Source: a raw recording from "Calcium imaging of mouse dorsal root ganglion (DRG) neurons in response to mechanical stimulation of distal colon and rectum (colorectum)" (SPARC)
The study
The authors image whole DRGs (T12 to S1) ex vivo, still connected to the colorectum, to characterize how colorectal sensory neurons respond to mechanical and chemical stimuli and where they lie in the ganglia.

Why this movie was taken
It is one of many recordings across animals, ganglia and stimuli, not chosen for its content, and may be uneventful. It shows the S1 DRG of a 20.1-week female (zymosan group). VGLUT2 sensory neurons express GCaMP6f (brighter when calcium rises); widefield. The stimulus, read from the file name, is fluid flow along the colorectal lining (mucosal shear); onset times are not recorded. "Lyr1" is unexplained, perhaps a focal layer. Only a small share of the neurons serve the colon. Top: fluorescence, reduced in size. Bottom: same field, aligned, each spot's rise over baseline relative to its surroundings (black none, white 8%), lightly smoothed; it hides field-wide changes, and movement, focus shifts or debris can light it up. Rings or crescents there are probably dust. 175 frames, 0 to 34.8 s, one in 12 of 2100 kept, so brief events may be missed. Scale unknown; the record's frame rate does not fit this file, so times are uncertain.

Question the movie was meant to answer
Do any neurons in this ganglion change calcium during mucosal shear, and if so which, when and where?

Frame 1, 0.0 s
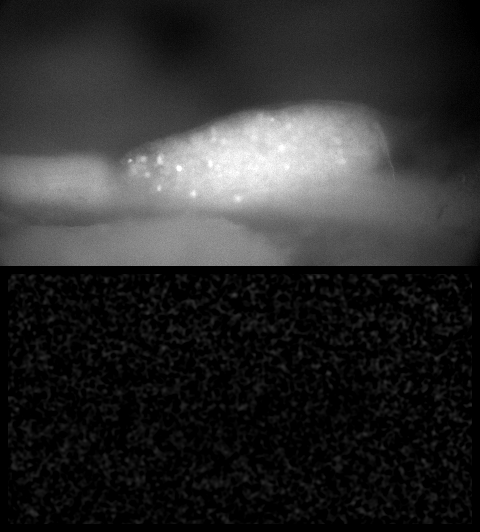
The S1 dorsal root ganglion holds the cell bodies of sensory neurons, each sending one axon branch to the periphery and another to the spinal cord. The few that serve the colorectum have endings in the gut wall. Flow along the lining should deform those endings, probably opening mechanically gated channels. If the spikes that follow invade the soma, voltage-gated calcium channels open and GCaMP6f brightens there, typically rising fast and decaying over about a second or more. The experiment asks whether mucosal shear recruits any of these cells, in an animal from the zymosan group, a treatment used elsewhere to sensitize colorectal afferents.

For now the ganglion appears to be at rest. VGLUT2 neurons packed through its depth give the whole body a diffuse glow, and it narrows at one end toward a nerve or root trunk. Discrete bright somata gather near that tapered end and along one margin, with fainter ones elsewhere. Their steady brightness could mean strong GCaMP6f expression, a superficial position in focus, or high resting calcium, perhaps from injury; one frame cannot separate these, and it is not evidence of firing. The rise-over-baseline map shows only fine grain, as strong outside the ganglion as within, so no neuron is detectably responding yet.

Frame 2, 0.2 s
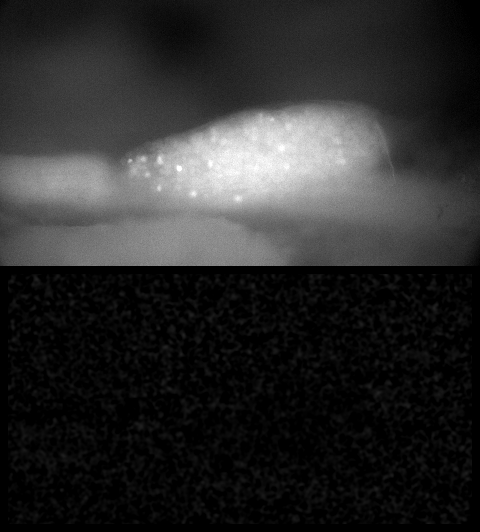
No neuron in the ganglion has changed its calcium detectably over this interval. The same bright somata near the tapered end and along the margin keep their brightness, and the rise-over-baseline map holds only fine grain that rearranges from one frame to the next, with no soma-sized spot standing out inside the ganglion. The grain is weaker than before everywhere, outside the ganglion as well as within, so that drop is measurement noise and not neurons falling quiet.

A burst of spikes reaching a soma would probably have left a GCaMP6f signal still visible here, because the indicator decays more slowly than this gap. One or two spikes in a deep cell could be lost in the glow of its neighbours. The silence says little about shear sensitivity, since flow may not have started and few of these cells serve the colon.

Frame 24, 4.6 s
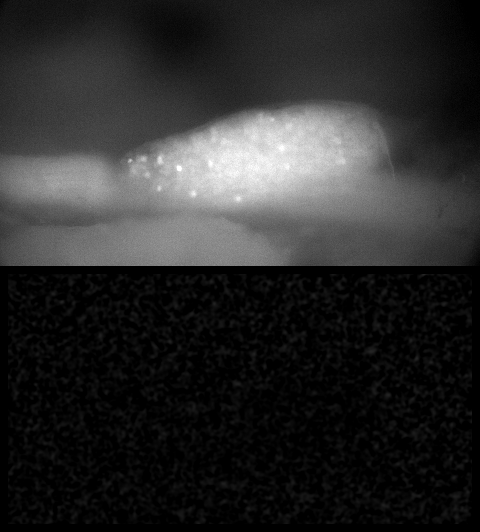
The ganglion stays quiet for these four-odd seconds, with no VGLUT2 neuron showing a calcium rise that lasts. The bright somata at the tapered end and along the margin hold their brightness, and the rise-over-baseline map carries only faint specks that come and go. One of the more visible specks now lies beyond the ganglion's edge, where none of its somata sit, which supports reading this grain as noise.

This longer stretch argues against sustained firing among the cells in focus, because repeated spikes would stack calcium in a soma and keep GCaMP6f raised across several samples. It also makes continuous bursting an unlikely reason for the bright somata, although steadily high resting calcium would look the same. If zymosan sensitized any afferents here, it has not produced detectable ongoing discharge. Whether flow has begun is still unknown, so this may simply be the pre-stimulus baseline.

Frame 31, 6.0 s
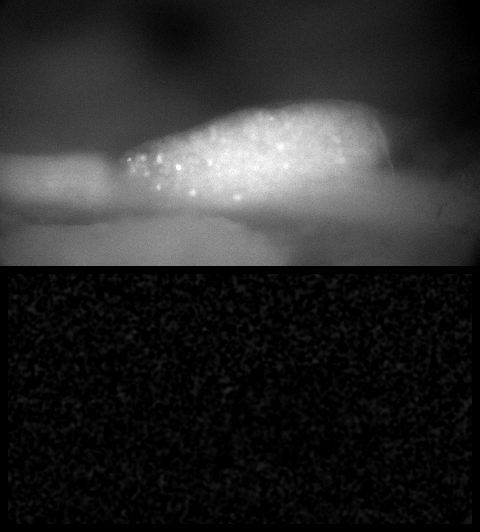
The ganglion remains at rest, with no VGLUT2 neuron showing a soma-sized calcium rise that persists. The bright somata at the tapered end and along the margin keep their relative brightness. A few faint flecks appear near the ganglion's upper edge in the latest frame, but they are no stronger than the grain elsewhere and have no clear precursor. A responding soma would probably brighten as a compact spot and then fade over several samples, so I would not count these flecks as a response unless they persist.

The preparation itself has just begun to move. Until 5.6 s the tissue sat almost still; from 5.8 s the ganglion, nerve trunk and underlying tissue start to shift together, by roughly a fifth of a small soma's width at 6.0 s, which can also create false flecks at bright edges. So abrupt a start is unlike slow bath drift and suggests a mechanical disturbance, perhaps flow starting or the gut contracting. If shear has begun, it has not yet recruited detectable somatic firing among the cells in focus.

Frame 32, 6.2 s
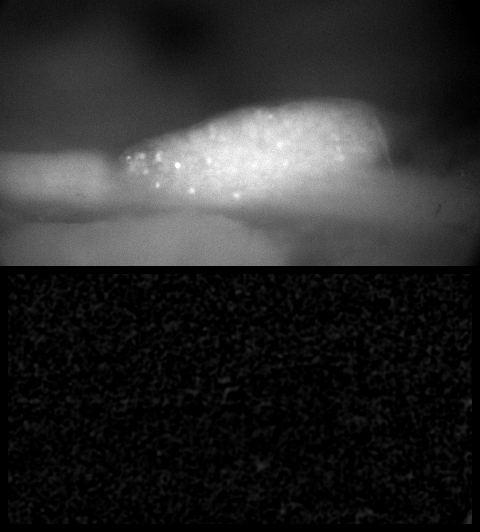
One VGLUT2 neuron may be starting to load calcium: a faint compact patch has appeared at the ganglion's lower margin, away from the bright somata. It is only slightly stronger than the grain, so it is a candidate until it persists.

The tissue is now moving clearly. The ganglion, nerve trunk and the tissue beneath shift together toward the ganglion's upper edge by about half the width of a small soma, within half a second of being almost still, while the bright somata keep their relative brightness. A sudden pull on the whole preparation would do this. Flow entering the colorectum is the likeliest cause, though a gut contraction or a knock to the bath is possible and nothing here reports the flow directly.

The flecks just inside the upper edge have lasted into a second sample, meeting part of the test I set earlier. They look like short streaks, however, and strengthen as the tissue moves, so imperfectly corrected motion is their likelier cause. The lower-margin patch is rounder, as a soma would be.

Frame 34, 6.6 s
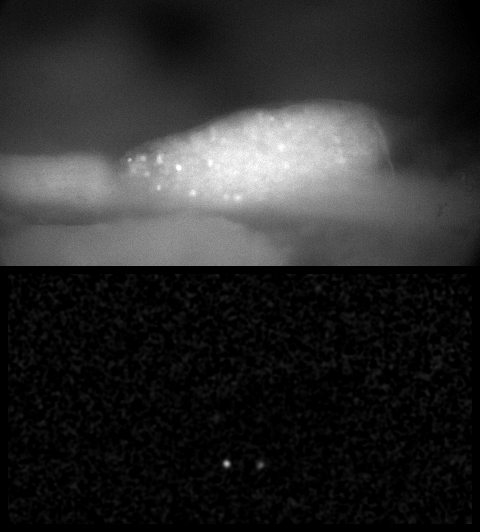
Two neurons at the ganglion's lower margin are now raising their calcium, the first convincing somatic responses in this movie. One, beside a steadily bright soma, was undetectable at 6.2 s, clear at 6.4 s and is now a compact spot, visible in the fluorescence itself. The other, farther from the tapered end, is the faint patch of 6.2 s and has risen more slowly; it has no crisp soma in the fluorescence, so it probably lies deeper or out of focus. Its growth at one place shows that the patch was early calcium entry.

Spikes arriving close together would let GCaMP6f climb like this. The tissue has shifted most of the way back, though not fully to its starting place, the upper-edge flecks have faded, and other bright somata show no such spots, so motion is an unlikely cause of the signals. The two cells responded within about half a second of the first movement, which suggests a shared mechanical input, probably shear starting, but a tug on the nerve or coincident spontaneous firing remains possible.

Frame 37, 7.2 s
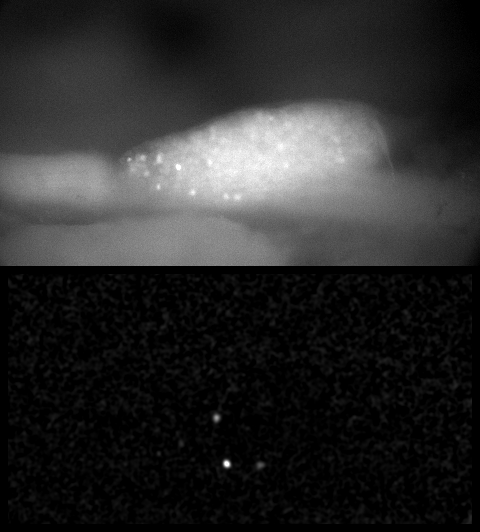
A third neuron has joined, so the ganglion now has at least three VGLUT2 neurons with raised calcium. The newcomer lies in the ganglion's interior, above the first responder. It was barely detectable at 6.6 s and has brightened in every sample since, without a crisp soma in the fluorescence, so it is probably deeper.

The cell beside the steadily bright soma kept rising to the top of the 8% scale, where the map can no longer show whether it has levelled off. GCaMP6f responds to a single spike within roughly a tenth of a second, so these longer climbs suggest repeated spikes adding calcium faster than it is cleared. The deeper lower-margin cell has stopped climbing and is slightly dimmer, perhaps because its firing has slowed.

The onsets are staggered by a few tenths of a second, probably too much for axonal conduction delay alone; different thresholds or ending positions could explain it. A very faint spot nearer the tapered end remains only a candidate. Recruitment strengthens the case for a shared input, but does not prove shear.

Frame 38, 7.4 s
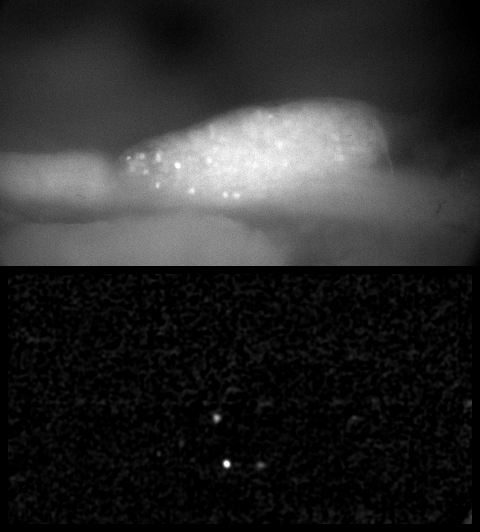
The same three VGLUT2 neurons hold their calcium up, and no further cell has clearly joined. The lower-margin responder stays at the top of the map's scale, so any further rise there is hidden. The interior cell and the deeper lower-margin cell barely change, so the interior cell's climb has slowed and its neighbour's slight dimming has not continued. Calcium entry and clearance may be roughly balanced by continued spiking, but GCaMP6f's slow decay could hide a pause this short.

The whole ganglion has stepped toward its upper edge again, while the three spots stay compact and fixed to the same cells in the aligned map. That further argues against motion as their cause. A repeated pull could come from pulsed flow, gut contraction or bath movement, and this step recruits no obvious new response. Faint streaks near the upper edge have returned with the shift, as at 6.2 s, so I read them as motion. The candidate nearer the tapered end remains too faint to count.

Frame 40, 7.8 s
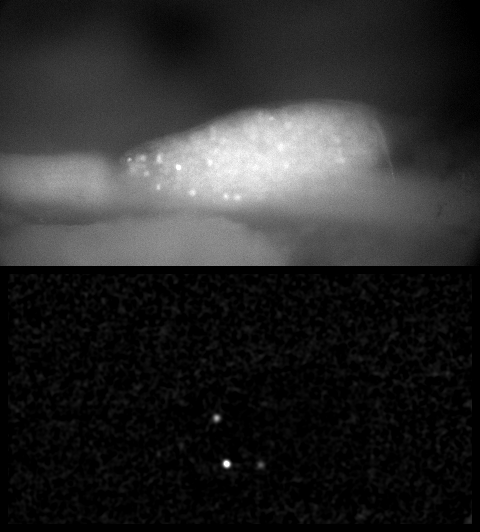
The same three VGLUT2 neurons keep their calcium raised, and no other cell has clearly joined them. The interior neuron is the most informative: its signal lies within the map's range and has held nearly level since 7.4 s. With GCaMP6f, a single brief burst should probably have begun to fade by now, so continued spiking is likely, although slow calcium clearance in a large soma could also sustain this plateau. The deeper lower-margin neuron is the same or marginally dimmer, while its brighter neighbour remains at the top of the scale, which would conceal a modest rise or fall.

The ganglion moved slightly farther toward its upper edge, then came back, and the upper-edge streaks faded with its return while the three somatic signals stayed. This separates the neuronal responses from motion more firmly. The candidate nearer the tapered end also weakened, so it was probably motion or noise. A sustained response fits ongoing shear, but the onset remains unknown.

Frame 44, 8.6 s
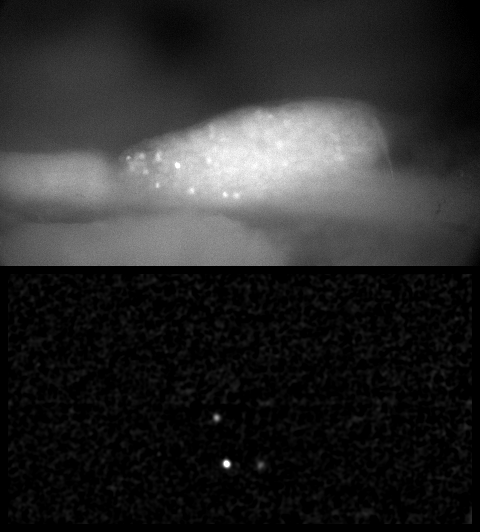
The same three VGLUT2 neurons stay active, with no clear sign yet that any is stopping. The interior one holds until about 8.2 s and looks slightly dimmer on the map at 8.6 s, but the drop is close to its sample-to-sample flicker and its last part coincides with tissue movement, so calcium entry and clearance are probably still near balance. The deeper lower-margin neuron is roughly level. Its brighter neighbour remains saturated on the map with no shrinkage of its bright core, which argues against a large fall there.

The whole ganglion steps toward its upper edge again at 8.6 s, after similar steps near 6.2 and 7.6 s. Between steps it never quite returns to where it sat before 5.8 s, so a steady pull seems to be added to the intermittent ones. Fluid being driven through the colorectum would do both, although three steps are few and the clock is uncertain. No neuron brightens visibly with this step. If the steps are flow pulses, somatic calcium does not visibly follow each one, though slow GCaMP6f decay could smooth such modulation.

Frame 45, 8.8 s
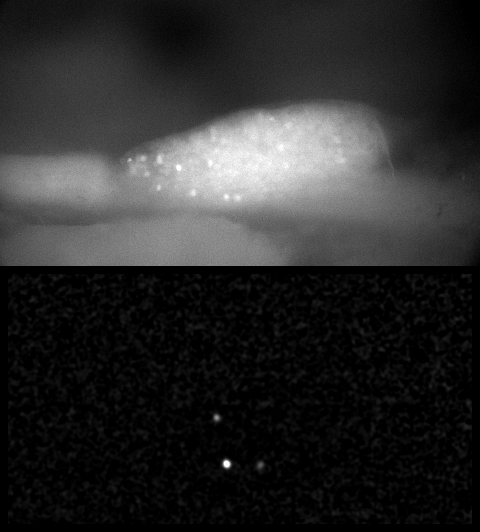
The same three VGLUT2 neurons remain active and no other cell joins them, while the ganglion drops back from its 8.6 s step. The interior neuron's signal on the map stays at about its 8.6 s level or slightly below and does not brighten as the tissue returns. In the fluorescence, however, the cell itself is close to its earlier level, so the small dimming on the map is not good evidence of calcium loss. Its spiking probably continues with little change.

The deeper lower-margin neuron is perhaps a trace dimmer, within frame-to-frame flicker. Its brighter neighbour is still at the top of the map's scale, with a core of unchanged size, so it has not fallen far. Neither the step nor its reversal visibly changes these signals, so the responses outlast individual movements. The ganglion still rests slightly off its original position, which would fit a stimulus that is still acting on the gut, though the flow itself is not seen.

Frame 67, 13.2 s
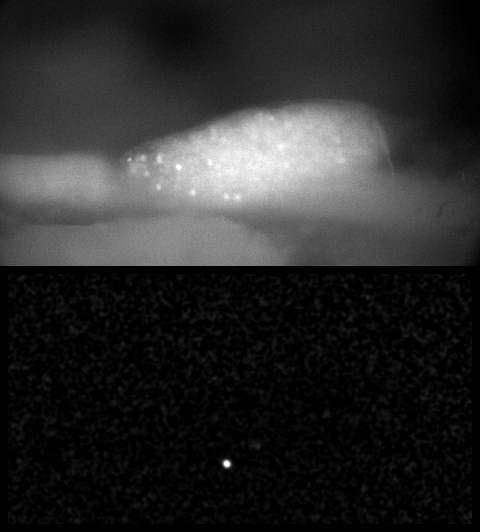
Two of the three responding VGLUT2 neurons have now returned to or close to baseline, and only the lower-margin cell beside the steadily bright soma stays clearly active. The deeper lower-margin neuron went first, falling from about 9 s and nearly lost in the grain by 10.2 s, as expected if spiking stopped and calcium was cleared. The interior neuron held most of its signal until about 11 s and then faded over some two seconds to a trace by 13.2 s, so its firing probably tapered off late.

The remaining neuron's core is at most slightly smaller but still at the top of the scale, so it probably keeps firing. Since about 9 s the ganglion has stayed slightly displaced and rocks by a few hundredths of a soma's width roughly twice a second, although the sampling may disguise the true rate. That fits pulsed flow continuing while two cells fall quiet, and so adaptation in them, but separate spontaneous bursts are not excluded. A faint, diffuse patch above and beyond the active cell, at a new site, is only a candidate.

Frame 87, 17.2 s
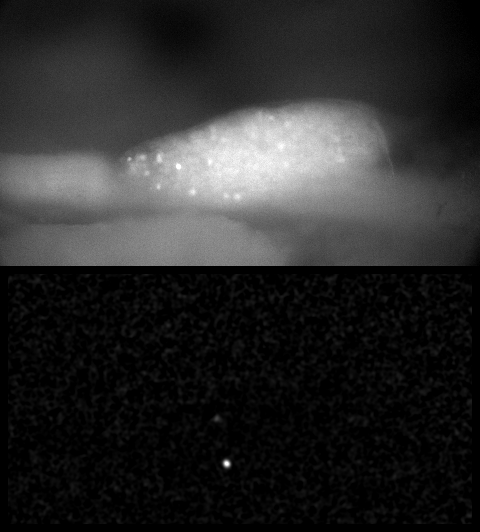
The persistent lower-margin VGLUT2 neuron wavers but keeps firing, while the interior neuron returns in a series of small pulses. The lower-margin cell's calcium slips from 13.2 s, dips by roughly a third near 16.4 s and has partly recovered by 17.2 s, so a brief slackening of its spikes was followed by renewed entry. The interior signal rises near 14.8, 15.8 and 16.8 s, decaying partly between, and is already past its peak at 17.2 s; it lies exactly where the earlier interior responder was. A few spikes each time would do this. The last pulse coincides with the lower-margin cell's recovery, which hints at a shared input.

The diffuse patch from 13.2 s vanished, then brightened again at the same place near 15.2 s and faded within about half a second. A sudden rise and quick decay, twice at one site, looks more like one or two spikes in a deep neuron than motion, since the tissue rocks throughout without lighting it. It is a probable fourth responder, though faint.

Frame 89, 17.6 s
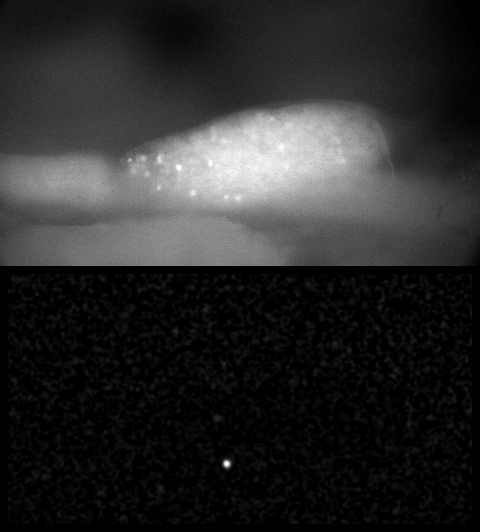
The interior VGLUT2 neuron's latest pulse of calcium is fading, while the persistent lower-margin neuron holds its calcium nearly level. The interior spot had already lost part of its brightness by 17.2 s, is weaker at 17.4 s and is near the grain by 17.6 s. Its return therefore probably reflects a few spikes whose calcium is now being cleared, not the start of another sustained discharge, although a signal this small could also dip through noise.

The ganglion drops back from its upper-edge position by 17.4 s. Some of the interior fading coincides with that movement, so focus may contribute to the last step, but the fall began before it. The lower-margin cell's core is unchanged within flicker through the same movement, so its recovery from the dip near 16.4 s has held for these few tenths of a second. Some ongoing spiking probably still supports its calcium, although slow clearance could look level for this long. No new neuron joins.

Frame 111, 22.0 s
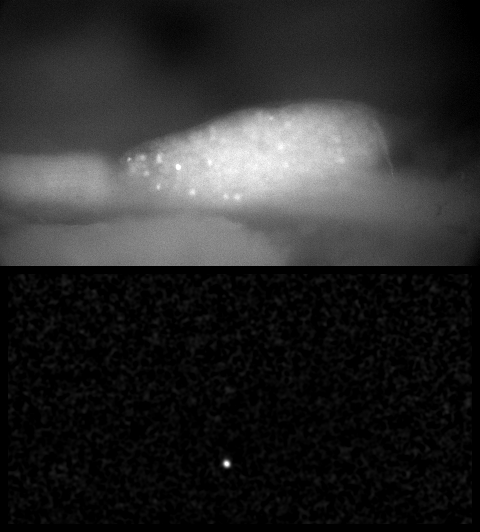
The persistent lower-margin VGLUT2 neuron has nearly stopped firing and then started again. Its calcium drops from near the map's ceiling at 17.6 s to a faint spot at 19.0 s and is almost gone from 19.8 to 20.2 s. It climbs abruptly by 20.4 s and is near the ceiling again from 21.2 s. In the fluorescence, too, the cell sinks away and returns while the steadily bright soma beside it stays visible, so focus is an unlikely cause.

A fall with a time constant near one second fits GCaMP6f and calcium clearance once spiking stops, so ongoing spikes probably sustained the earlier plateau. The ganglion stays displaced and keeps rocking by the same amount throughout this pause, so flow probably did not stop; the neuron's own adaptation and bursting, or a local change in force at its endings, are likelier. The interior neuron gives small pulses near 20.8 and 21.4 s, close to the restart, hinting at shared input.

The probable fourth neuron flashes a third time at 18.8 to 19.2 s, above the deeper lower-margin cell, which itself stays silent.

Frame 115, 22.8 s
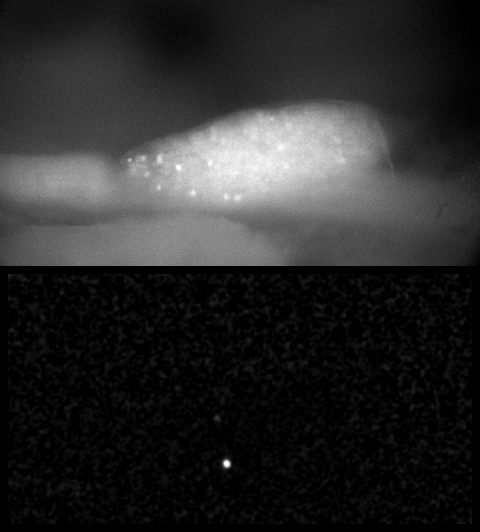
The persistent lower-margin VGLUT2 neuron is still loading calcium, and the interior neuron has begun another small response. The lower-margin cell's saturated core is clearly wider at 22.8 s than at 22.0 s, after a slight dip near 22.2 s, so calcium entry again outpaces clearance and its renewed spiking has not yet adapted, though the map's ceiling hides how far it has risen.

The interior spot is lost in the grain at 22.2 s, a trace at 22.4 s, then a compact faint spot at 22.6 and 22.8 s. Its position above the lower-margin cell fits the earlier interior responder. Persistence at one site makes noise unlikely, and the signal's small size suggests only a few spikes, or a deep soma blurred by overlying cells.

Both cells rising together again, as they did near 17 and 21 s, strengthens the case for a shared input, perhaps a momentary change in flow or gut tension. The interior cell's pulses die away while its neighbour stays loaded, however, so they are not rigidly coupled, and coincidence remains possible. The deeper lower-margin neuron stays silent.

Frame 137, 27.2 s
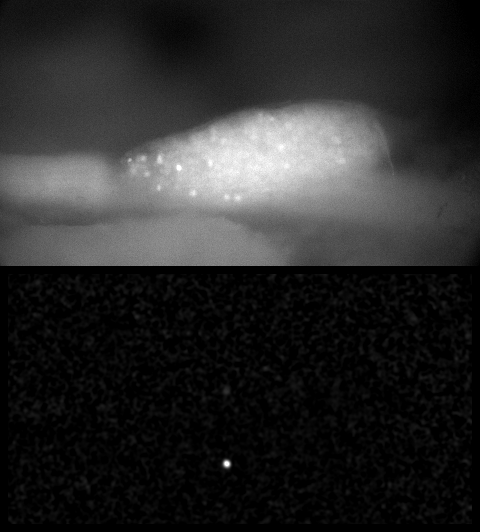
The persistent lower-margin VGLUT2 neuron is now firing unevenly. Its calcium falls well below the map's ceiling to a low near 23.8 to 24.0 s, jumps back by 24.4 s, dips again near 25.0 s, recovers by 25.8 s, and after a shallower dip near 26.4 s is back at the ceiling at 27.2 s. Pauses in spiking would let clearance win briefly, and renewed bursts would reload the soma. The tissue rocks by about the same amount throughout, so these swings do not follow any visible change in the pull on the preparation.

The interior neuron stays faintly active until about 24.8 s, fades at 25.0 s and is lost by 25.8 s, while the lower-margin cell is climbing. This opposite end to their responses suggests that each neuron has its own threshold or adaptation, even if the input is shared.

A faint patch appears just inside the ganglion's upper margin, mostly present from 23.0 to 25.2 s, weaker near 25.8 s, and back from 26.2 to 27.2 s. The same rocking left this site dark between about 10 and 21 s, so motion alone does not explain it; a weakly active deep neuron is likely, though motion probably adds to its flicker.

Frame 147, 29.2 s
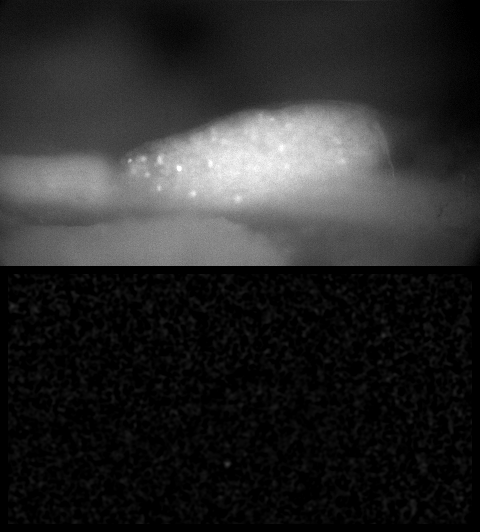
The persistent lower-margin VGLUT2 neuron has largely stopped firing, just as the pull on the preparation ends. The displacement and rocking present since about 6 s cease between 27.6 and 28.0 s, when the ganglion settles back near its starting place and lies still; flow has probably been switched off. The neuron's signal is still at the map's ceiling at 27.6 s, starts down by 27.8 s, then falls in every sample to a faint spot at 29.2 s, while the steadily bright soma beside it remains. The smooth fall, with a time constant near one second, fits pump- and buffer-limited clearance plus GCaMP6f decay, with few or no new spikes. Unlike the pause near 20 s, this one coincides with a change in the tissue, so losing the stimulus is the likelier reason.

The probable fourth neuron flashes again at 28.2 s, after the stillness begins, so not every spike needs flow. The upper-margin patch also reappears briefly at 28.2 to 28.4 s before sinking into the grain.

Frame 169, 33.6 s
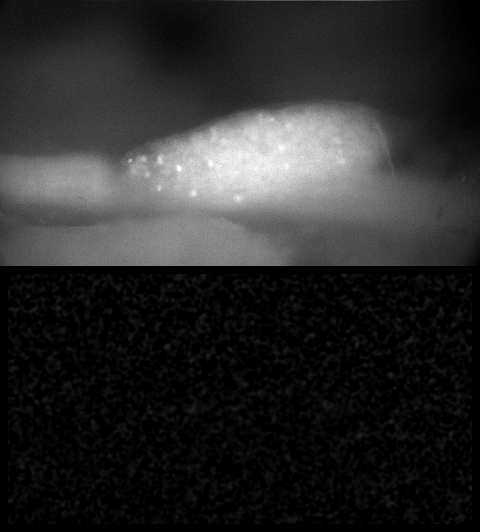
The ganglion has returned to rest, with all three strongly responding VGLUT2 neurons now at baseline. The lower-margin cell loses its last detectable calcium at about 30 s and shows no rise in any later sample to 33.6 s, while the steadily bright soma beside it stays in view. Its residual GCaMP6f signal vanishes within about a second, as expected if spiking had stopped and calcium was being pumped out. This silence is already longer than the pause near 20 s, and the tissue has lain still since 28 s, so loss of the mechanical input is a better explanation than another lull between bursts, though single spikes could go unseen.

The interior, deeper lower-margin and probable fourth neurons stay silent. The upper-margin site shows one more weak flash near 29.4 to 29.6 s, with the tissue still, and then nothing; that argues against motion as its only cause. A very faint, diffuse patch in the broad part of the ganglion at 32.8 and 33.6 s barely exceeds the grain and is not a response.

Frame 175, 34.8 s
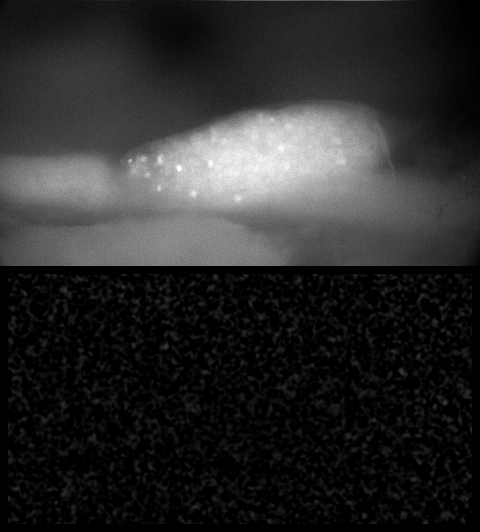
The ganglion stays at rest to the end of the recording, with no VGLUT2 neuron raising its calcium again. The responder sites remain at baseline while the steadily bright somata keep their brightness, and the faint patch in the broad part does not develop. The grain strengthens in the last sample, but equally outside the ganglion, so it is measurement noise and not renewed firing. The lower-margin neuron has now been quiet for nearly five seconds, and the tissue has stayed still with it.

Over the whole movie, three neurons responded from about 6 to 7 s: one for about four seconds, one for several seconds with weak returns, and one in repeated bouts until about 27.6 s, when it began to clear. Two weaker sites, above the deeper lower-margin cell and at the upper margin, are probable extra neurons. The main responses began within a second of the tissue being displaced and ended as it was released, so they were probably driven by the flow stimulus. Whether shear itself, stretch of the gut wall or traction on the nerve excited them cannot be told here, nor can zymosan's contribution be judged.

